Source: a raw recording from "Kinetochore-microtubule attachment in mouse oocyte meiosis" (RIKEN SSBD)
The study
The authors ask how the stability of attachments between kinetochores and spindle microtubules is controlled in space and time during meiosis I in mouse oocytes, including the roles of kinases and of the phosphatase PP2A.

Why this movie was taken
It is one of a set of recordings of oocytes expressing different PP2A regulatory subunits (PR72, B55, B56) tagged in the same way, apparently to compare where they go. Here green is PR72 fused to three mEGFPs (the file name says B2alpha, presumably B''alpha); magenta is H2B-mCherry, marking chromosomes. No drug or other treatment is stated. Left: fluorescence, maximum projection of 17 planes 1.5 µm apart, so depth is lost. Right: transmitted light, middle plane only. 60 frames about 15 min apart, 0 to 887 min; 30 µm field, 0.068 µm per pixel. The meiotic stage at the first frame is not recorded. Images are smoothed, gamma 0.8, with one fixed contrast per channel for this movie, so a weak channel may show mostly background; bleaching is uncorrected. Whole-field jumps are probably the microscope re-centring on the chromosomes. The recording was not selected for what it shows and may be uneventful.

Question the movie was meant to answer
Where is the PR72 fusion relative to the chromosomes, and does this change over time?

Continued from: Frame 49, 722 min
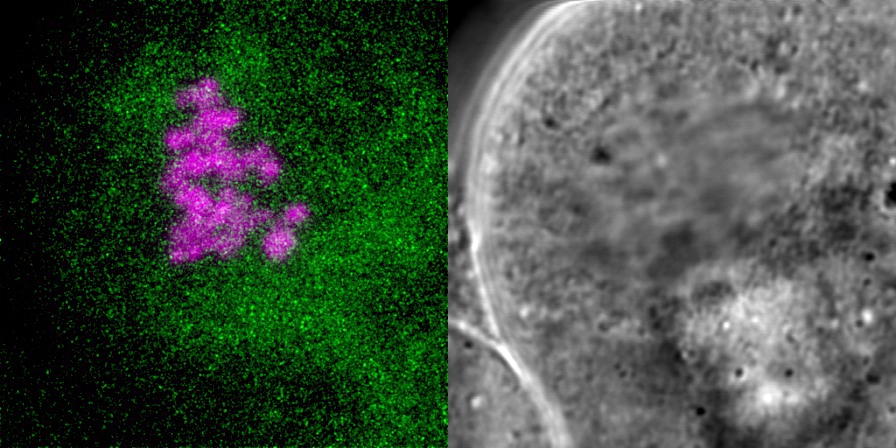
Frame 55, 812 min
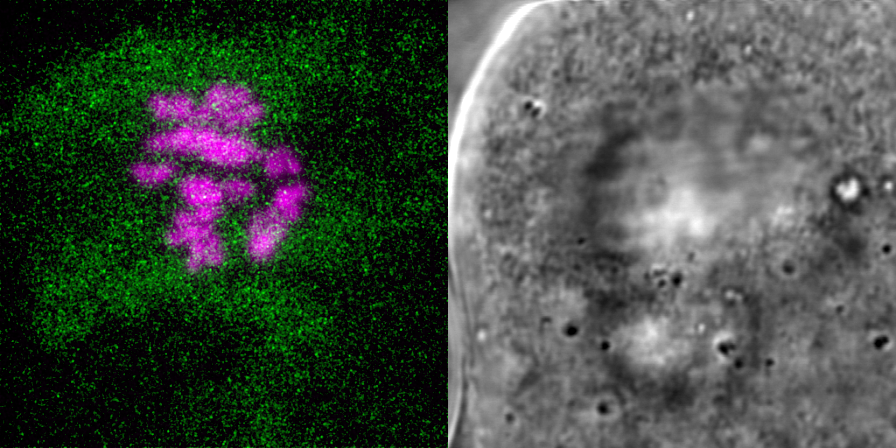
The egg's dyads remain gathered in meiosis II but do not settle into a clean metaphase plate, so the congression seen by 722 min has slowed or stalled, or the plate is tilted towards us. The H2B-mCherry group stays roughly 12 µm long and 9–12 µm wide, without steady narrowing. Many dyads lie side by side across it, most clearly at 782 and 797 min, as expected if opposing microtubules orient sister kinetochores along a common spindle axis. Their arrangement keeps changing: a central gap opens at 767 min and closes by 782 min, then several dyads form an arc along one side by 812 min. Dynamic attachments plus spindle rocking could explain this; microtubules are unlabelled. No sister separation is evident. Unfertilised mouse eggs normally arrest at metaphase II, but that arrest is not established here.

PR72-3mEGFP remains strongest in cytoplasm around the organelle-poor zone. The low-signal area farther from the chromosomes may reflect changed geometry or imaging volume. Specks over dyads form no consistent foci, so prolonged alignment brings no detectable recruitment.

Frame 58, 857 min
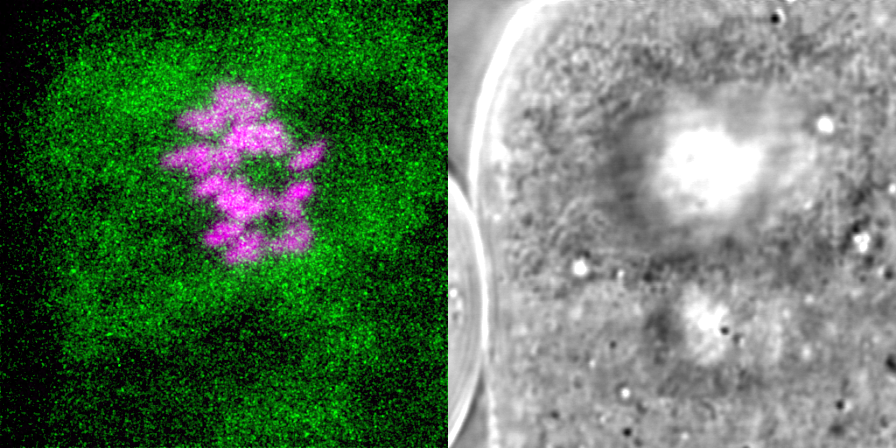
The egg's dyads remain in meiosis II, more than five hours after anaphase I, still rearranging without forming a tight metaphase plate. At 827 min the H2B-mCherry group stretches to about 14 µm as one dyad trails from an end; by 842 min the group is compact again. By 857 min it remains about 12 by 11 µm, with two internal gaps. Many dyads still lie roughly parallel, across the group's long dimension. Opposing microtubules may orient sister kinetochores while attachments keep adjusting, although spindle tilt could make a plate look broad. No sister separation is evident.

PR72-3mEGFP brightens, mainly by 857 min, in cytoplasm and over dyads alike. Transmitted light also brightens then, so changed optics or focus may contribute. PR72 stays low beside the dyads and roughly over a second smooth patch lacking visible chromatin. That favours a signal that follows granular cytoplasm, including possible autofluorescence, over specific spindle exclusion. With no paired foci, recruitment to dyads remains undetected.

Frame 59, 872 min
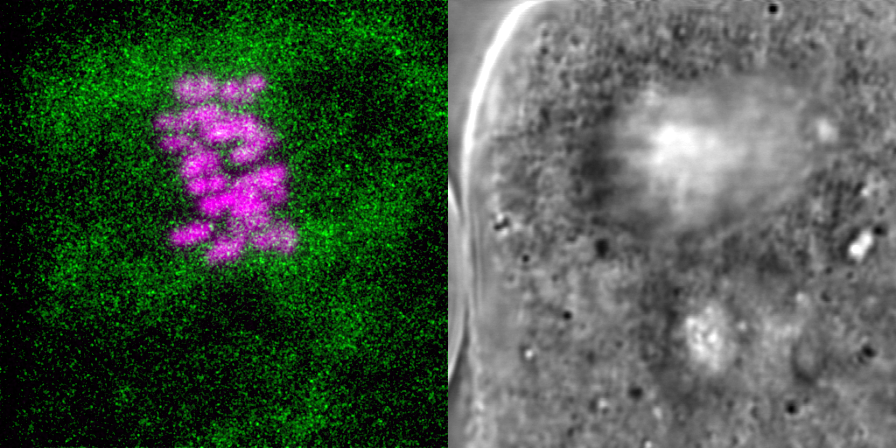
The egg's dyads draw into a somewhat narrower array, a modest step toward alignment, but meiosis II still shows no clean metaphase plate. The H2B-mCherry group stays about 12–13 µm long while its width falls from about 11 to 9 µm. The two gaps seen at 857 min close or shift as dyads from one flank move inward, and a cleft now divides upper from lower dyads. Several bodies separate from their neighbours at both ends, so order is not improving everywhere. Many long axes run roughly along the now oval organelle-poor zone, with the chromosomes spread across it toward one side. This fits a bipolar spindle still adjusting attachments, although its tilt may have changed and microtubules are unseen. No sister separation is evident.

PR72-3mEGFP dims again as transmitted light dims, so its rise at 857 min was probably not regulation. It remains low in the organelle-poor zone beside the dyads, and scattered specks over them form no paired foci, so recruitment remains undetected.

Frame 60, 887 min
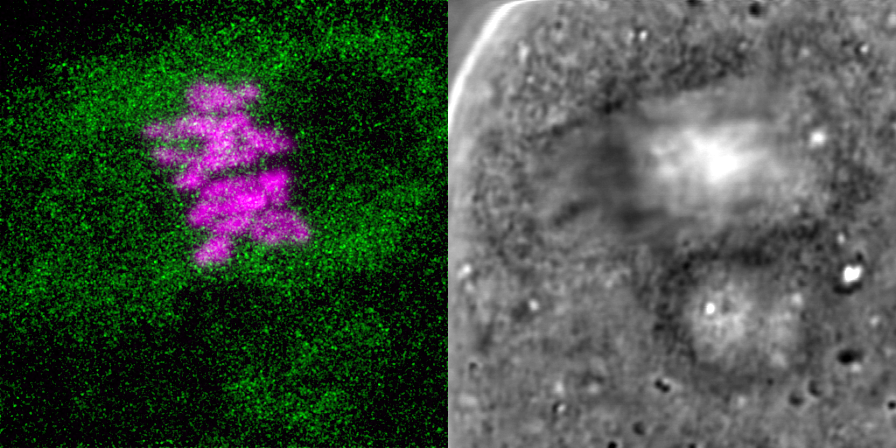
The egg's dyads are still adjusting in meiosis II when the recording ends, almost six hours after anaphase I, and no clean metaphase plate has formed. The H2B-mCherry group stays about 12 µm long, but neighbouring dyads crowd into less distinct masses, while a few protrude from the flanks and widen it again to about 11 µm at its broadest. The narrowing at 872 min was therefore not steady progress. The cleft between upper and lower dyads is sharper, but a gap in projection need not mean separation in depth. Many long axes still run roughly along the organelle-poor zone, fitting bipolar attachment with shifting microtubule forces or spindle tilt. Sister separation is not evident, and metaphase II arrest remains unproven.

PR72-3mEGFP remains cytoplasmic and low beside the dyads, with scattered specks but no paired foci. After the envelope opened, neither meiosis I nor this part of meiosis II brought detectable chromosomal enrichment. A weak bound pool remains possible, and without an unlabelled control, autofluorescence cannot be separated from the fusion.

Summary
A mouse oocyte divides its chromosomes twice, using spindles built without centrioles, and keeps nearly all its cytoplasm. Here the germinal vesicle broke down between 30 and 45 min, probably through rising CDK1 activity. Chromatin condensed, began to separate by 75 min, and formed an open ring of mostly separate bodies, probably bivalents, by 120–165 min. These gathered centrally from about 210 to 286 min. By 361 min about 20 bivalents probably formed a metaphase I plate seen face-on. The array turned about 25° between 331 and 361 min, then persisted with local shifts and small rocking, consistent with dynamic attachments, though microtubules and kinetochores were unlabelled.

Homologues separated between 526 and 541 min, about eight hours after envelope breakdown. Chromosomes clustered by 571 min without visibly rebuilding a nucleus, and a polar body was evident by 601 min. The egg's cluster opened from 646 min and dispersed into dyads by 692 min. These regathered by 722 min, but kept rearranging without a clean plate or evident sister separation until 887 min.

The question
The movie answers partly. PR72-3mEGFP is mainly cytoplasmic and shows no lasting chromosomal enrichment. It is excluded from the nucleus at 0 min and enters by 45 min. Through metaphase I it is slightly to clearly weaker over chromosomes than beside them. The one marked exception, about 1.4 times brighter over the compact egg chromatin at 631 min, is a patch that has faded by 661 min and may be overlying cytoplasm. Two other PR72 oocytes show no chromosomal foci either. A B56 oocyte with the same tag shows bright paired foci on its bivalents, so such recruitment can be seen this way; a second B56 oocyte shows only weak signal in meiosis I, so a weak or brief PR72 pool could be missed.

The signal also becomes lower around the chromosomes from about 226 min. One PR72 oocyte lacks this dim zone and one B56 oocyte has it, so it is not a specific property of PR72 and may reflect organelles or autofluorescence. Frame-to-frame brightness changes mostly follow transmitted light, so they are probably from the acquisition. There is no unlabelled control.

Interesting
1. PR72 stays out of the intact nucleus. The envelope may keep this PP2A subunit from chromatin until breakdown, or the triple tag may make it too large to enter. Exclusion is fairly certain; its cause is not. Compare smaller tags with antibody staining, and block nuclear export.

2. Dyads do not settle into a clean plate between 722 and 887 min. In other mouse oocytes, prometaphase II congression takes about 70 min (PMC6680117), and here at least 195 min pass after the dyads disperse. Attachments may be immature, PR72 overexpression or imaging may disturb them, or the plate may be tilted. B56 oocytes filmed the same way also keep broad groups late, which argues against a PR72-specific effect. Label microtubules and kinetochores, image in three dimensions, and compare with uninjected and unimaged eggs.

3. The metaphase I plate turns about 25° in one direction between 331 and 361 min, then swings about 5° one way and back between 451 and 481 min. Large inclusions in the cytoplasm do not share the first turn. The spindle may swivel as it settles, through motor-generated torque or actin-driven flow, or it may tilt. The early turn is fairly secure from one oocyte; its cause is unknown. Track kinetochores and poles in three dimensions at shorter intervals across many oocytes, then inhibit kinesin-5 or actin.

